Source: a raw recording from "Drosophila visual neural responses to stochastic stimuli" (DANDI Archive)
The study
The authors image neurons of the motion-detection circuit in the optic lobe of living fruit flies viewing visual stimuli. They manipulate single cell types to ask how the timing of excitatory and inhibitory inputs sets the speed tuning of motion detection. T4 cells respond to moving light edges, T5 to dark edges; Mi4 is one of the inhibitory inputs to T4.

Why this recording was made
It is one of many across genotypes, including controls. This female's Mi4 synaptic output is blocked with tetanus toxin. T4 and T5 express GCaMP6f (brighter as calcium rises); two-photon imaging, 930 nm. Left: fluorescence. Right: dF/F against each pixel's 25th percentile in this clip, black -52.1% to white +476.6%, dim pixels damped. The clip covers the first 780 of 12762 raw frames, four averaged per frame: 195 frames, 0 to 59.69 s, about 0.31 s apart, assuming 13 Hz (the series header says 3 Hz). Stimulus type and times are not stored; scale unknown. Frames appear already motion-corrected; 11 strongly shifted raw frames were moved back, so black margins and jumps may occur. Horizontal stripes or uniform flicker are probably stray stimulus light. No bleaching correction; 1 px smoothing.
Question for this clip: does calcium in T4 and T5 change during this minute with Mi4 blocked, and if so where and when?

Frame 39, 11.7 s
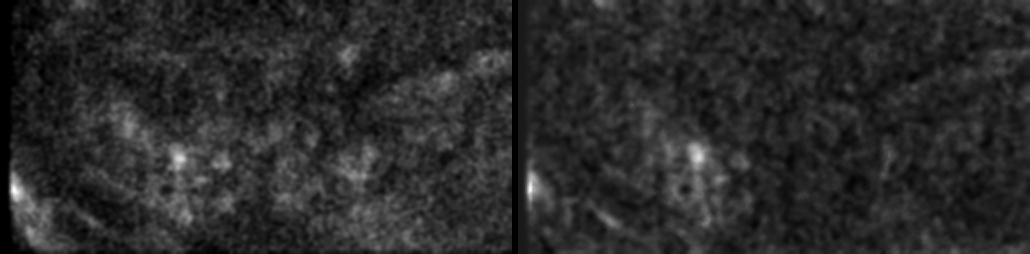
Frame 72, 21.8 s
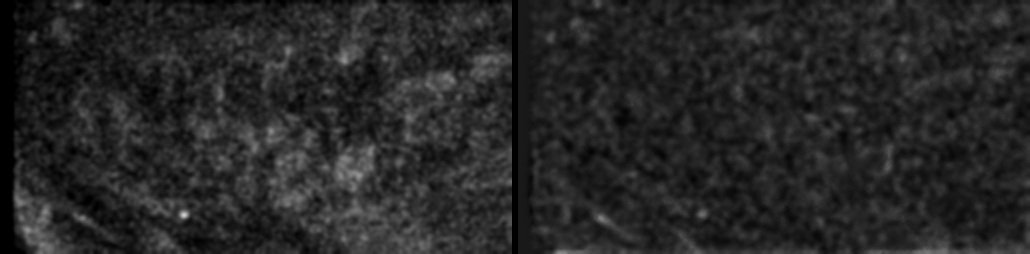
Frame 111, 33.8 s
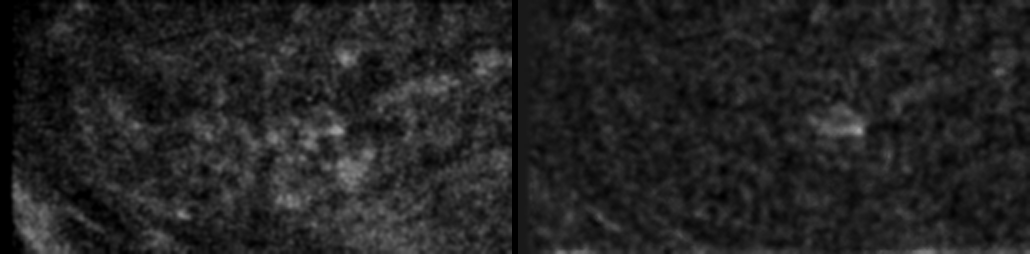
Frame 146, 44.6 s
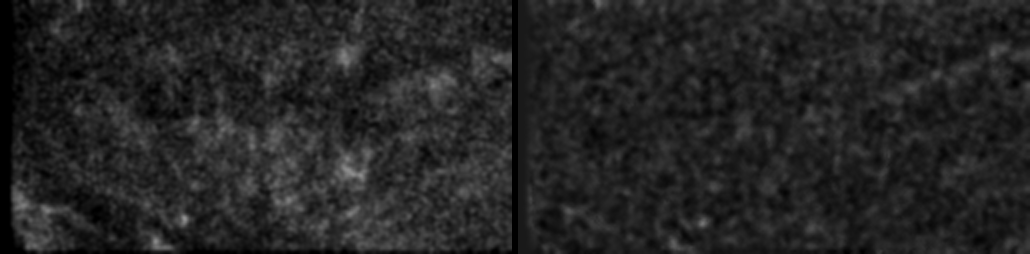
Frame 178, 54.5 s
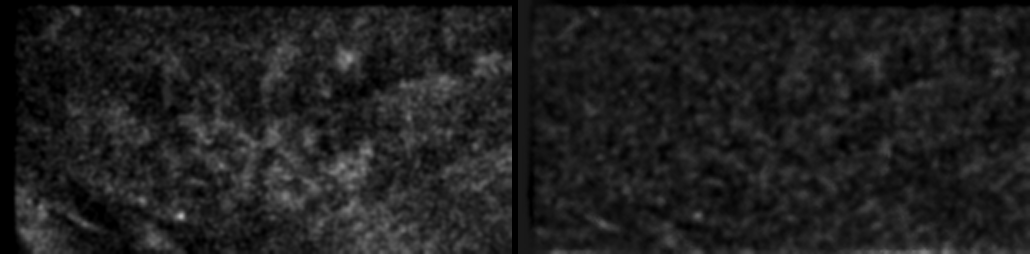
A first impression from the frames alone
Opposite calcium sweeps take different routes through the T4/T5 processes with Mi4 blocked. The sweeps at 11.4 to 15.4 and 23.7 to 25.8 s run rightward along the lower neuropil and across the large cluster. Those at 33.2 to 35.1 and 45.5 to 47.7 s run leftward along processes above it. T4/T5 axons sort into lobula plate layers by preferred direction, so separate routes are what surviving direction selectivity would look like. T5 alone could provide it, and the layers are not marked, so this is suggestive only.

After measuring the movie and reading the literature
Opposite motion sweeps light separate T4/T5 bands
In one fly whose Mi4 neurons are silenced, calcium waves moving in opposite directions across the T4/T5 motion-detecting cells light two different bands of tissue, much as in two comparison flies with working Mi4 and as the known sorting of these cells by preferred direction predicts.

What could not be tested comes first. Lobula plate layers are not marked, the stimulus is not stored, each sweep is one trial, and no T4-only or T5-only recording was available. The clip can show that opposite waves use different pixels, but not which layer or cell type they belong to.

T4 and T5 form a map of the visual field, and each subtype sends its axon to the layer for its preferred direction. A moving edge should make a calcium wave, and opposite motion a reversed wave elsewhere. The first reader reported this in a fly with Mi4 output blocked, and in this fly the pixels agree. Four of four sweeps are present, two each way. Same-direction maps correlate at 0.51 and 0.49, opposite ones at 0.04-0.19. Direction preference from one pair of sweeps predicts the other pair at 92% of testable pixels.

Depth is the main worry, because the image flips between two states about every three seconds. Within state A, the first rightward band lies 23-28 pixels below the first leftward band in five of five bins. Maps correlate at 0.56 for the two leftward sweeps but 0.07 and 0.10 across directions, while resting structure matches at 0.92-0.94. Averaging and smoothing cannot move a band that far. State B is thinner: the leftward pair correlates at only 0.13 there. Separation is also incomplete, since leftward pixels keep 28-42% of their signal in the first rightward sweep, and at the strictest threshold one opposite-direction overlap nearly equals the same-direction one.

Response epochs recur at the same times across flies, so the waves are visual. The held-out preference repeats clearly in two of five other movies, the Mi1 control (98%) and Mi1-Slo (83-87%), and weakly in the slo-RNAi control (61-76%). It fails in one further Mi4-blocked fly (47-49%) and cannot be tested in the other, where second sweeps are weak. Thus one of three Mi4-blocked flies shows it. Bands in the Mi1 control also overlap partly.

Inference, about 80% likely: opposite motion drove different T4/T5 subtypes, probably in different lobula plate layers. That organisation is established in intact flies; the nearest paper opened is PMC5582866, with PMC8769539 and PMC5047565 close behind. New here is only one Mi4-blocked fly showing it. Since T5 carries the same indicator and CT1 and C3 also inhibit T4, nothing shows that T4 survives the block. The source paper could not be opened. The finding is real in this fly, and ordinary.

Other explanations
1. Different depth: about 4%. State-matched maps keep the separation in state A (0.56 vs 0.07 and 0.10) and background matches at 0.92-0.94. State B is too thin to test sweeps 3-4.
2. In-plane shift, threshold, averaging or projection: about 2%. See a check. Four-frame averaging (0.31 s) and 1-px smoothing blur timing and can mix the two states at transitions, but cannot move a band by 23-28 px. The dF/F panel was not used for measurement.
3. Bands reflect polarity or neuropil (dendrites vs terminals) rather than layers: about 11%. Pairing by travel direction argues against polarity alone, if polarity alternates within each pair; neuropil identity stays open.
4. The two directions were shown at different screen heights: about 3%, untestable here.
5. Spontaneous waves: under 1%. Epochs near frames 38-47 and 108-118 recur in all six flies.

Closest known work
Nearest: PMC5582866 (opened). T4/T5 project to four lobula plate layers by preferred direction (citing Maisak et al. 2013), with nearly uniform preferred direction within each layer. Same principle; gratings and edges, no Mi4 block. What is left as new: one fly with Mi4 output blocked in which the segregation is visible, without knowing whether T4 or T5 carries it.
PMC8769539 (opened): GCaMP6f in T4/T5 terminals, ON and OFF edges, layered tuning; no Mi4 block.
PMC5047565 (opened): each cardinal direction activates its own sublayer; GCaMP5, no block.
PMC7069908 (opened): review placing Mi4, C3 and CT1 on T4's null side; no such recording.
PMC13211874 (opened): silencing C2 or C3 reduces T4 direction selectivity; other cells. Cites Strother et al. 2017 on suppression from Mi4, which I did not read.

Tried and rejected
Rejected: image-state alternation as the cause; small shifts; an effect of Mi4 block on the separation, as it is also in comparison flies.
Not supported: Mi4-specific loss of every second sweep.
Results that went against the reading: other3 held-out agreement 47-49%; slo-RNAi r 0.04 in one of two tests and map r 0.19 for 3-4 against 0.20 for 1-3. Other3 and other2 show no same-direction advantage for both pairs (0.11, 0.07 and 0.00, 0.11). In the Mi1 control, thresholded overlap is 0.74 for 1-3, above 0.48 for 1-2 and 0.71 for 3-4, and 40% of pixels active in sweeps 1 or 3 exceed threshold in both, so bands there overlap partly. Both same-direction correlations exceed all four opposite ones in only 3 of 6 flies.
The first registration script failed on a library argument and was rerun.

